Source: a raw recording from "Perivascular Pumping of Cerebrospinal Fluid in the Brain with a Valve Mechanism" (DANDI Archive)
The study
The authors image penetrating branches of the middle cerebral artery in living mice at two depths, 0 and 100 µm, and puff air at the whiskers to study functional hyperemia, the blood-flow response to neural activity. The wider project asks how arterial wall motion could move cerebrospinal fluid along the spaces around these vessels.

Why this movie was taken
It is one of many recordings across animals, depths and repeats, not picked for what it shows, so it may be uneventful. This one is from a female C57BL/6JRj mouse, 80 days old, at 0 µm, the upper plane. One grayscale panel shows FITC dye in the blood (910 nm excitation), so lumens are bright and their width reports diameter. The round profile near the centre is the penetrating artery in cross-section; other vessels lie around it. The clip covers 0 to 89.04 s in 178 frames: baseline 0 to 30 s, air puffs 30 to 60 s (protocol timing), no stimulus after. Each frame averages 57 raw frames (about 0.5 s), so heartbeat pulsation is not resolved. Contrast is fixed; motion and bleaching are uncorrected. Comb-like edges are a scan artefact. The scale is not recorded and the fluid itself is not labelled.

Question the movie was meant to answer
Does the width of the artery's lumen, or of the other vessels, change over the recording, and if so when and in which direction relative to the air puffs?

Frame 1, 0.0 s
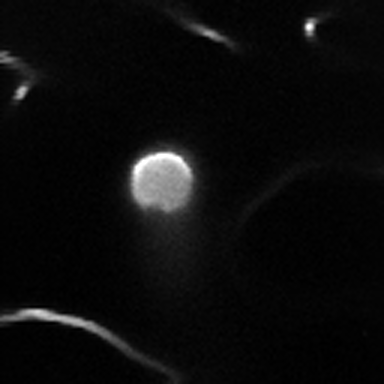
The penetrating artery is at rest, carrying blood from the brain surface down into the cortex, with its lumen held open by the balance between blood pressure and smooth-muscle tone. FITC fills the plasma, so the lumen appears as a nearly circular profile, far wider than the neighbouring vessels, some of which are probably capillaries. Red cells exclude the dye, so the brighter crescent along one edge may be a cell-poor plasma layer, though a tilted vessel could also produce it. A small notch indents the opposite edge, perhaps a fold in the wall or the start of a branch, and the haze beyond it is probably an out-of-plane stretch of the same artery. The muscle, endothelium, astrocyte endfeet and surrounding fluid space are unlabelled, so only the inner boundary of the wall can be followed.

In other work, whisker stimulation excites barrel cortex, and signals from neurons and neighbouring cells relax arterial muscle within seconds, raising flow; capillaries change width less. The puffs from 30 to 60 s test whether this artery dilates, which could also displace the fluid around it. This is the pre-stimulus reference, and one averaged frame cannot show whether tone is steady or already drifting with spontaneous vasomotion.

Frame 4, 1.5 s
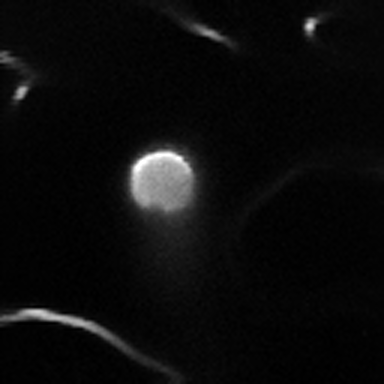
The artery's lumen widens by about 3% over these first 1.5 s. Its bright-crescent edge and both sides move outward while the notched edge hardly moves, so this is a change of width rather than a sideways shift. Arterial muscle may be relaxing, perhaps because the animal stirs as scanning starts, but several other recordings in this set also open with such a rise, so settling of the preparation or scanner could contribute. The notch keeps its place, so it belongs to the wall or a branch opening rather than to a passing clump of blood cells. The bright crescent also persists, which fits either a steady cell-poor layer or a tilted lumen.

The tiny vessel seen nearly end-on, far from the artery, dims to a thin arc at about 1.0 s and then brightens again. The other vessels hold their positions meanwhile, so red cells briefly crowding out the plasma are at least as likely as a movement of the brain through the focal plane. The long, narrow vessel keeps its width. So short a stretch cannot say whether the widening belongs to slow vasomotion.

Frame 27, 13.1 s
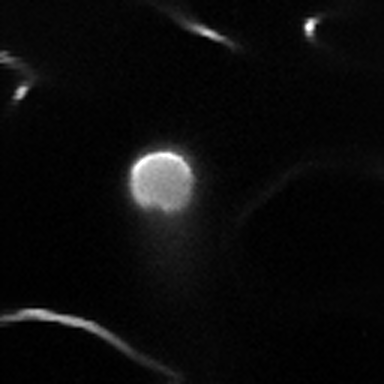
The artery relaxes a little further and then tightens again. Its lumen widens by another 2% to a maximum at about 4 to 4.5 s, then narrows slowly until at 13.1 s it is about the width it had at 1.5 s. The bright-crescent edge travels out and back most. In other work, spontaneous vasomotion in cortical arteries occupies roughly 0.05 to 0.25 Hz [PMC12361817], so a rise and fall this slow fits spontaneous tone change, although the early part may still include settling at the start of the recording. No stimulus has been given. The notch stays in place, and the long narrow vessel keeps its width.

The tiny end-on vessel again thins to a dim arc at about 9 s, then recovers within half a second, and it dims once more near 11 s. The faint curved vessel flickers too, but not in step with it, and neither vessel changes position. Independent half-second flickers fit uneven packing of red cells and plasma in each small vessel better than tissue shifting in depth, which should alter them together, though small movements from breathing cannot be excluded.

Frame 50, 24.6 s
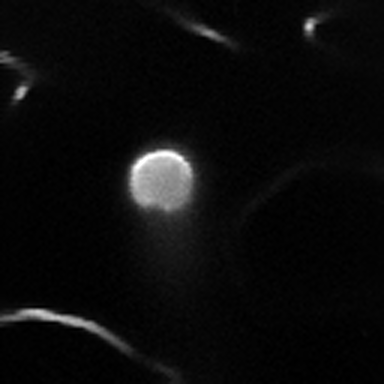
The artery first tightens slightly, then begins to relax in the last second of this stretch. Its lumen narrows by about 2% until roughly 21 to 23.6 s, then widens by about 2.5% by 24.6 s. The bright-crescent edge moves out most and the sides spread a little, while the other vessels keep their positions, so the artery itself is changing rather than the whole tissue. No puff has been given, so this onset is spontaneous, perhaps vasomotion or a response to the mouse moving.

The long narrow vessel shows that its blood can stall. From about 14 s a dark patch sits near the end of its tail, with a little dye visible beyond it, and stays there for about 10 s, partly filling around 19 s. By 24.6 s the end of the tail has refilled and a dark gap lies nearer the in-focus stretch. Dye on both sides of the gap fits a group of blood cells excluding plasma, held for seconds and then pushed along, better than a plane cutting the vessel at changing depths. The move coincides with the artery's widening, so rising driving pressure may have dislodged the cells. The in-focus stretch keeps its width.

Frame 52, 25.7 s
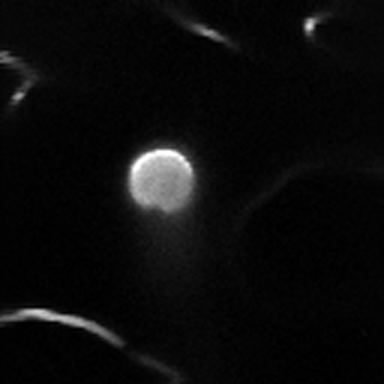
The artery is relaxing spontaneously about 4 s before the puffs are due. Its lumen widens by a further 1.6%, about 4% wider than 2 s earlier. Both sides and the bright-crescent edge move outward, which a sideways shift could not produce. No stimulus has been given, so this is vasomotion or a response to the animal moving; in other work, brief twitches and fidgets alone dilate cortical arteries [PMC8802326].

The smaller vessels change locally. In the hairpin-shaped vessel the bright spot shortens and slides along one limb, away from the bend, and faint dye shows toward the bend. In the long narrow vessel the dark gap moves further from the tail toward the in-focus stretch, and the tail beyond stays filled. Neither vessel is displaced as a whole and the other small vessels do not move, so blood cells shifting within individual capillaries explain this more simply than a depth shift. A wider level of a tapering artery reaching the plane could mimic dilation, but it would not by itself explain these local changes.

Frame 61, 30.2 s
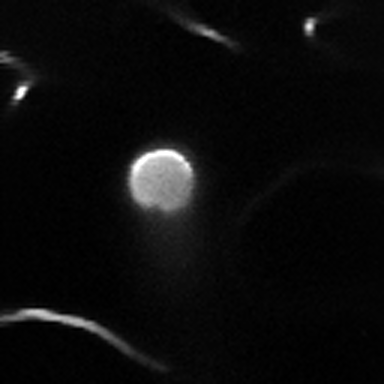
The artery enters the puff period still dilated from its spontaneous relaxation. Its lumen has eased back by only about 1% since 25.7 s and remains roughly 3% wider than before the rise began at about 24 s. The dilation has therefore persisted for several seconds. Puffs are due to have begun only about 0.2 s ago, too recently for an arterial response, so this lumen is the state from which any response starts, but it is not the resting width.

In the long narrow vessel the dark gap edges farther from the tail until about 26.7 s, then retreats; by 27.7 s it is back in the tail, and from about 28.2 s the end of the tail is dark again. A gap that reverses fits blood cells held in a capillary whose flow is stalled or briefly reversing. The hairpin's spot stays short at first, then by 30.2 s lengthens toward the bend and brightens well above its usual level, while the tiny end-on vessel dims at about 29 s and recovers. These changes do not coincide across vessels, so local plasma and cell flow explain them better than a shared depth shift.

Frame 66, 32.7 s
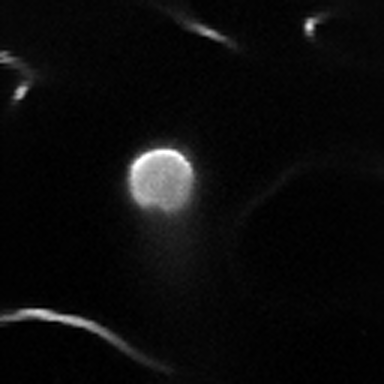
The artery has not dilated further about 2.7 s into the puff period. Its lumen keeps its width, still slightly above the baseline average because of the spontaneous relaxation before the puffs, and both sides stay in place. In awake mice, arteries given whisker air puffs reach a first peak within about 5 s [PMC9780254], so a response could still be about to start, and dilation already present could leave less room for it. The movie cannot confirm that each puff reached the whiskers.

The smaller vessels mostly return to their earlier look. The hairpin's bright spot fades from its 30.2 s peak, and the far end of the long narrow vessel's tail slowly refills with dye over these seconds, as if its held blood cells are clearing. The long narrow vessel's in-focus stretch keeps its width, and no small vessel is displaced. These gradual, separate changes fit cells and plasma redistributing in individual capillaries, and none of them shows capillary dilation.

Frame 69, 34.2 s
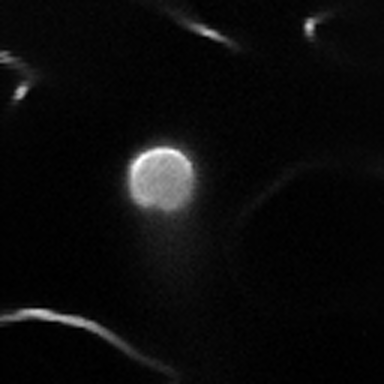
The artery dilates about 3 to 4 s into the puff period. Its lumen widens by nearly 4% between 32.7 and 34.2 s, fastest at about 33 s. The bright-crescent edge moves out most, both sides move outward and the notched edge does not move inward, so the wall is spreading rather than the whole artery shifting. Smooth muscle relaxing to a neural signal would do this. In other recordings of this set, from this mouse and two others, arteries also widen fastest about 3 s after nominal puff onset, so a response to the puffs is likely. It is not certain, because the spontaneous step at 24 to 26 s was equally large and equally fast.

The smaller vessels keep their positions to within a small fraction of the artery's wall movement, which argues against a depth shift as the main cause. The long narrow vessel keeps its width while the far end of its tail fills further with dye, consistent with better flow downstream or with cells clearing for their own reasons. The peak is small beside dilations of about 20% reported in awake animals [PMC7556878].

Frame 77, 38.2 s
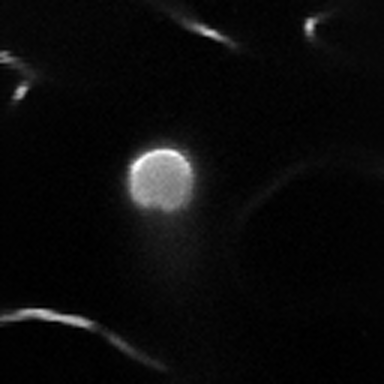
The artery holds its dilation for about 2.5 s and then starts to tighten, although the puffs should still be running. Its lumen stays near its maximum until about 36.7 s, then narrows to about 2% below the peak by 38.2 s, still wider than before the rise. The bright-crescent edge returns most. Arterial muscle is regaining tone, perhaps because the neural drive adapts or because each response is brief. In awake mice, dilation to sustained puffs can instead keep growing [PMC9780254], so this response is both small and short-lived.

The long narrow vessel receives another group of blood cells. Its tail dims at about 37.2 s, the dim patch lies nearer the in-focus stretch at 37.7 s, and by 38.2 s a sharp-bordered gap sits at the edge of that stretch, which keeps its width. The patch advances in the same direction as the gap at 24.6 to 25.7 s, from the tail toward the in-focus stretch, with dye on both sides. Cells excluding plasma as they move slowly along the capillary explain this better than a change in focal depth.

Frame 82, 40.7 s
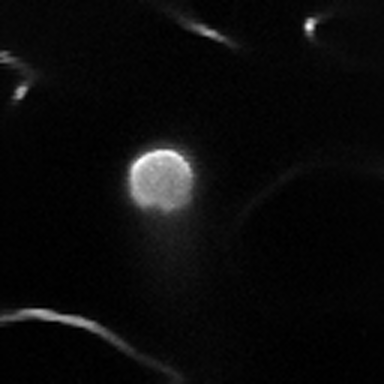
The artery keeps tightening slowly nearly 11 s into the puff period. Its lumen narrows by about another 1% and is now only slightly wider than before its rise at 33 s, mostly because the bright-crescent edge is creeping back. The dilation is therefore ending while the puffs are due to continue, which suggests either a fading neural signal or a response that comes in pulses.

The long narrow vessel's gap stays in nearly the same place from 38.2 to 40.2 s, shifting back and forth by only a fraction of its own length, and the end of the tail is dark again for most of this time. At 40.7 s the gap vanishes, the whole vessel dims faintly, and the tail's end refills. A group of blood cells held for about 2 s and then released, moving too fast to resolve in a half-second average, would produce this sequence. In other work, capillaries in awake cortex stall briefly in this way, losing red-cell passage and oxygen until flow resumes [PMC12340613]. The vessel's in-focus stretch keeps its width, so neither capillary dilation nor constriction is needed.

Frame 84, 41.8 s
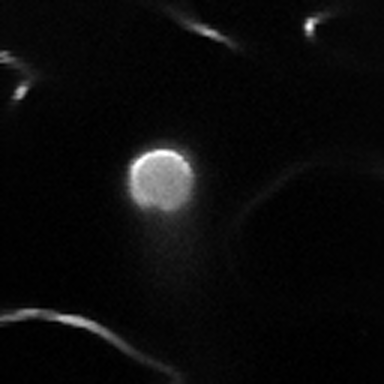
The artery has regained nearly all the tone it lost in its first puff-period dilation. At 41.8 s, nearly 12 s into the puffs, its lumen is about as wide as at 32.7 s, before that dilation began, and the notch stays in place.

The long narrow vessel now carries its dim patch into the in-focus stretch. At 41.3 s a short patch with a sharp border opens there; by 41.8 s it has moved farther from the tail, the stretch behind it has brightened, and the tail stays filled. Dye on both sides shows that the lumen is open, and the steady direction away from the tail makes moving blood cells that exclude plasma the best explanation. They are slow, since fast-moving cells would average out over half a second. The tiny end-on and faint curved vessels flicker slightly without moving, so no tissue shift is needed to explain the patch, and nothing implies constriction.

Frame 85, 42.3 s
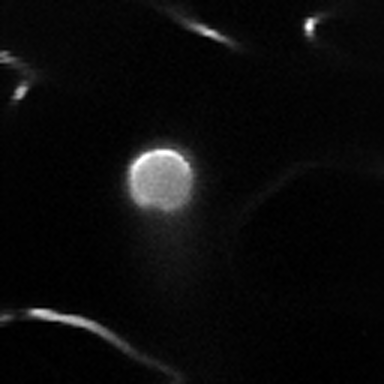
The artery is probably starting to relax again about 12 s into the puff period. Its lumen widens by about 1.3% in this half second, with the bright-crescent edge and one side moving outward. One frame is little evidence, but the step is larger than the usual frame-to-frame scatter of about 0.5%.

In the long narrow vessel, the dim patch has moved along the lumen rather than simply filling in. Plasma dye now brightens where the patch lay at 41.8 s, and the gap lies farther from the tail, with faint dye still beyond it. This continues the movement seen half a second earlier in the same direction, which strongly favours a group of blood cells excluding plasma as they pass. If it is one cluster, it advanced roughly a third of an artery width in half a second, probably slow for a capillary. The vessel stays in place, and the refilled stretch keeps its width, so neither a depth shift nor constriction is needed.

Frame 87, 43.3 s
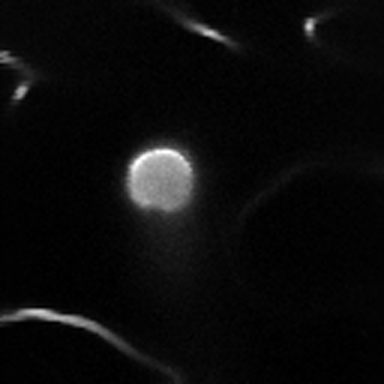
The artery dilates a second time about 13 s into the puff period. Its lumen widens by a further 2.6% in this second, about 4% wider than at 41.8 s and equal to the first peak at 34.2 s. The bright-crescent edge and one side move out most, the opposite side a little, and the notched edge hardly at all. The two peaks lie about 9 s apart, and the spontaneous widening at 25 to 26 s preceded the first by a similar interval. Repeated neural drive from the puffs could cause this, but so could vasomotion near 0.1 Hz that was already under way.

The long narrow vessel becomes continuously filled with plasma dye again. Its dim gap is fainter by 42.8 s, as the border of the bright stretch creeps away from the tail, and is gone by 43.3 s. Together with its movement since 41.3 s, this fits a cluster of blood cells passing out of view just as the artery widens. The vessel's bright stretch keeps its width, so refilling need not mean capillary dilation.

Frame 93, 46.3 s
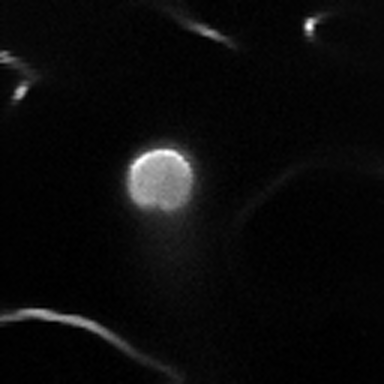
The artery holds its second dilation for about 1.5 s, then tightens. Its lumen stays near its maximum until about 44.8 s and has narrowed by about 3% at 46.3 s, 16 s into the puff period. Its crescent edge and one side draw in while the small vessels hold their positions, so arterial muscle regaining tone is the likeliest cause. This second rise and fall copies the first in size but is briefer.

A new group of blood cells passes through the long narrow vessel. The end of its tail darkens at 43.8 to 44.3 s, a faint dimming lies farther in at 44.8 s, a sharp-bordered gap reaches the edge of the bright stretch at 45.3 s, and it partly refills by 45.8 s and is gone by 46.3 s. The dark patch moves one way, from tail to bright stretch, with dye on both sides, and the hairpin barely changes. A travelling cluster fits this far better than a depth shift. It pauses near the place where the gap at 38 to 40 s was held, so a narrow point or bend there may slow cells. The bright stretch keeps its width.

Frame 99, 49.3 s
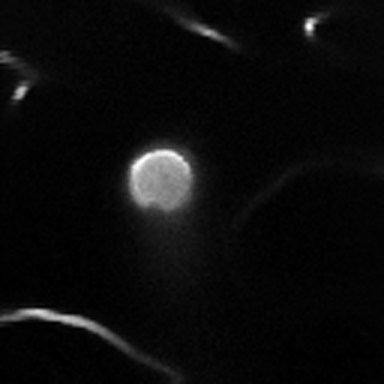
The artery goes on tightening slowly about 19 s into the puff period. Its lumen loses about another 1% between 46.3 and 49.3 s and is now about 4% narrower than at its 43.3 s peak, close to its average baseline width. One side and the bright-crescent edge draw inward a little. This is the tail of recovery from the second dilation rather than a new constriction, and no third dilation has begun although the puffs should still be running.

The long narrow vessel stays filled with plasma dye along its visible length in the frames shown, without the gaps seen at 41 to 45 s, so its flow is probably fast or even enough that cells average out. Its steady width gives no sign of capillary dilation. The end-on and curved vessels change only slightly in brightness.

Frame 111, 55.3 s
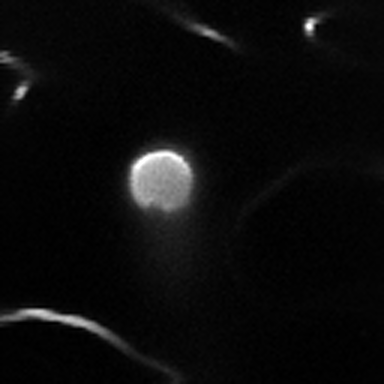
The artery completes its recovery and dips slightly below its average baseline width during the puffs. Its lumen narrows by about 2% to a low at about 53.3 s, some 6% below the 43.3 s peak, and recovers by about 1% at 55.3 s. Arterial tone is therefore back to rest or slightly above it, although the puffs should continue until 60 s. The response, if these dilations were one, has not been sustained; in awake mice, arteries can keep widening through 30 s of puffs [PMC9780254]. Weak neural drive, adaptation or puffs that missed the effective whiskers would each fit.

The long narrow vessel stays filled at a steady width for most of this stretch, but a partial dimming enters its tail at about 54.8 s and lies nearer the bright stretch at 55.3 s. It is fainter than the earlier gaps, as would be expected of a smaller or faster group of blood cells. The faint curved vessel's near limb flickers without moving, and the hairpin barely changes.

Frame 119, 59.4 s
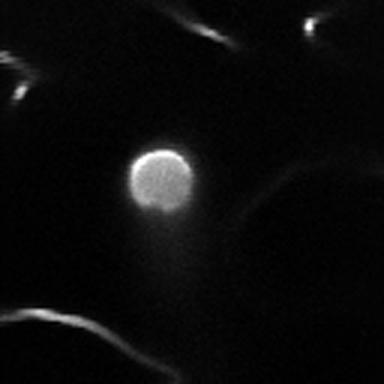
The artery reaches the last second of the puff period with nearly resting tone. Its lumen drifts wider by roughly half a percent between 55.3 and 59.4 s, close to the frame-to-frame scatter, and ends at about its average baseline width. After the two transient dilations peaking at 34 and 43 to 44 s, no third one has appeared in the last 15 s of stimulation. The movie cannot separate a neural response that faded from puffs that stopped reaching the effective whiskers, or from spontaneous tone that merely happened to peak twice.

Two faint dimmings pass along the long narrow vessel, one continuing from its tail at 55.3 s and spreading across the bright stretch at 55.8 s, and another from about 58.9 s. They are weaker than the earlier gaps and fit small groups of blood cells moving faster. The tiny end-on vessel dims at 56.8 s and recovers by 57.3 s, while the curved vessel's near limb flickers. These do not occur together, so red cells in individual capillaries explain them at least as well as depth shifts. The long narrow vessel keeps its width.

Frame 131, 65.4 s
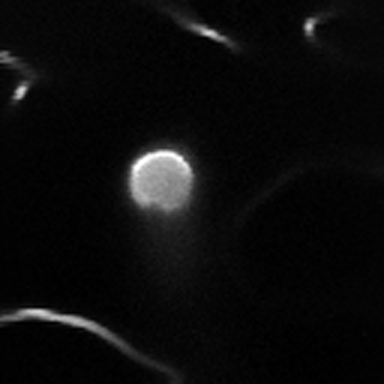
The artery shows only a slight widening as the puffs end. Its lumen is about 1% wider at 62 to 63.4 s than at 59.4 s, then slips back to slightly below that starting width by 65.4 s. This is small enough to be spontaneous drift, although several arteries in other recordings of this set dilate strongly at about 62 to 63 s, so a weak response to the last puffs or to their ending remains possible. There is no large recovery to see because the earlier dilations had already subsided by about 50 s; its absence says nothing about whether they occurred.

The tiny end-on vessel dims at 60.4 to 60.9 s, recovers by about 62.4 s and is dim again at 65.4 s, and the faint curved vessel's near limb varies in how far it can be followed. These flickers continue after the puffs and are not shared by the other small vessels, so they look like ordinary red-cell passage. The long narrow vessel stays filled at a steady width, and the hairpin barely changes.

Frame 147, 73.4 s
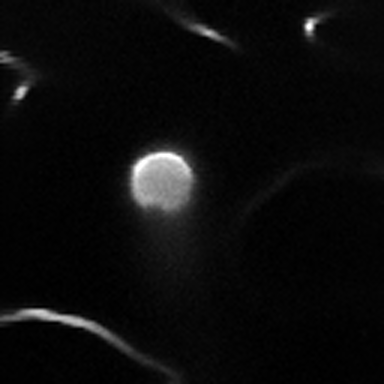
The artery gains tone slowly about 13 s after the puffs were due to end. Its lumen narrows by roughly 1.5 to 2% between 65.4 and 73.4 s and is now about 2% below its average baseline width. The bright-crescent edge draws inward most and the notched edge hardly moves, while the two sides shift slightly the same way, so a real narrowing is combined with a tiny displacement of the artery. The change builds over several seconds and exceeds the frame-to-frame scatter, so I read it as a mild rise in muscle tone. In other work, dilations can be followed by an undershoot, but the last clear dilation here ended more than 20 s earlier, so spontaneous drift is more likely.

The faint curved vessel and the tiny end-on vessel flicker in brightness by 73.4 s but stay in place. The long narrow vessel stays filled at a steady width, and the hairpin barely changes.

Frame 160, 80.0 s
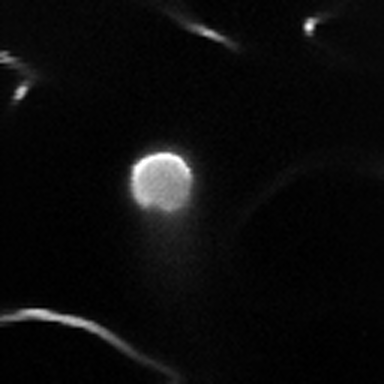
The artery continues to narrow very slowly about 20 s after the puffs were due to end, with no rebound or new dilation. Its lumen loses a little under 1% between 73.4 and 80.0 s and is now about 3% below its average baseline width. The bright-crescent edge accounts for most of the change, and the notched edge stays put. A gradual rise in muscle tone is the simplest reading. The artery's lumen and the obliquely cut vessel far from it also brighten slowly over this period, so a slow drift of the tissue in depth may contribute to this part of the decline.

The notch stays at the same place on the wall, while the tiny end-on vessel and the faint curved vessel vary a little in brightness. The long narrow vessel remains filled at a steady width in the frames shown, with no return of its earlier gaps.

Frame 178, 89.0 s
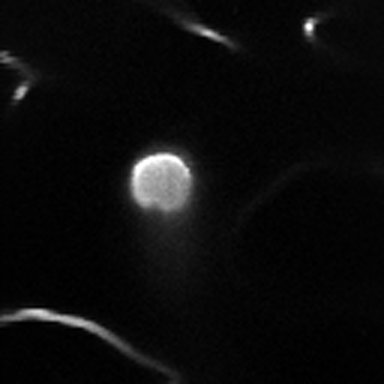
The artery ends the recording at its narrowest, 29 s after the puffs were due to stop. Its lumen widens by about 1% near 84.5 s and then narrows to about 1% below its 80.0 s width, some 4% below its average baseline and 9% below its peaks during the puffs. Much of that recovery came within about 8 s of the 43 s peak, and the rest was a slow decline after the puffs, probably rising muscle tone with some contribution from slow tissue drift. The artery's wall therefore did move during the puffs, by enough to displace some surrounding fluid, though that fluid is unlabelled and heartbeat pulsation is averaged out. A missed stimulus cannot be excluded, because equally quick widening occurred before the puffs.

The tiny end-on vessel dims at 83.0 and 86.0 s and recovers by 89.0 s, while other small vessels do not dim with it, so passing red cells are a likely cause. The long narrow vessel stays filled at a steady width, and its gaps have not returned since the faint ones near the end of the puffs.

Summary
The penetrating artery's width reports the balance between blood pressure and smooth-muscle tone, and only its plasma is labelled. The lumen changes by several percent during the recording. It widens by about 5% over the first 4.5 s (partly, perhaps, settling as recording starts), narrows slowly to 23 s, then widens by about 4% at 24 to 26 s, before any puff. During the puffs it widens by about 4% twice more, peaking at 34 and 43 to 44 s, each time about 5% above its average baseline width. It has recovered by about 50 s, shows a slight hump near 63 s and ends about 4% below baseline.

The walls spread on three sides while neighbouring vessels stay almost still, so these fast steps are unlikely to be tissue movement. The slow late narrowing may include some drift in depth, since an obliquely cut vessel and the artery's lumen brighten then.

The long narrow vessel kept its width. Dark gaps, held for up to about 10 s, moved along it and once reversed, as stalled blood cells would.

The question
Yes for the artery, with a caution about cause. Its lumen widens from about 33 s, roughly 3 s after nominal puff onset, again at 42 to 43 s, and narrows from mid-puff onward; average width during the puffs is about 2% above baseline. In other recordings of this set, including one from this mouse at 100 µm, arteries also widen fastest at about 33 s, but by more, up to 16% for this first response. That supports a weak response to the puffs. The equal, unstimulated step at 24 to 26 s means one recording cannot prove it. The long narrow vessel shows no clear width change; the fainter vessels cannot be judged.

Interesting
1. The peaks at about 26, 34 and 43.5 s are 8 to 9 s apart and begin before the puffs. Spontaneous vasomotion (0.05 to 0.25 Hz in other work [PMC12361817]) or fidgeting [PMC8802326] could set this rhythm and the puffs merely ride on it. Confidence is low to moderate. Repeated trials with movement and pupil tracking, and no-puff controls, would test it.

2. The wall moves unevenly: across the recording the bright-crescent edge travels about a tenth of the artery's width, several times more than the notched edge. The notch may mark a branch or attachment that tethers the wall, which could make fluid displacement one-sided; in simulations and tissue measurements, dilation does move fluid in this space [PMC7441569]. Confidence is low to moderate, since a tilted or tapering artery could add to the effect. Labelling the wall and fluid would test it.

3. The long narrow vessel's stalled cells begin to move at about 24.6 s, just as the artery widens, and its tail refills up to the 34 s peak. Arterial dilation may help dislodge held cells downstream. Confidence is low, because other gaps moved while the artery narrowed. Fast line scans with labelled blood cells would test it.

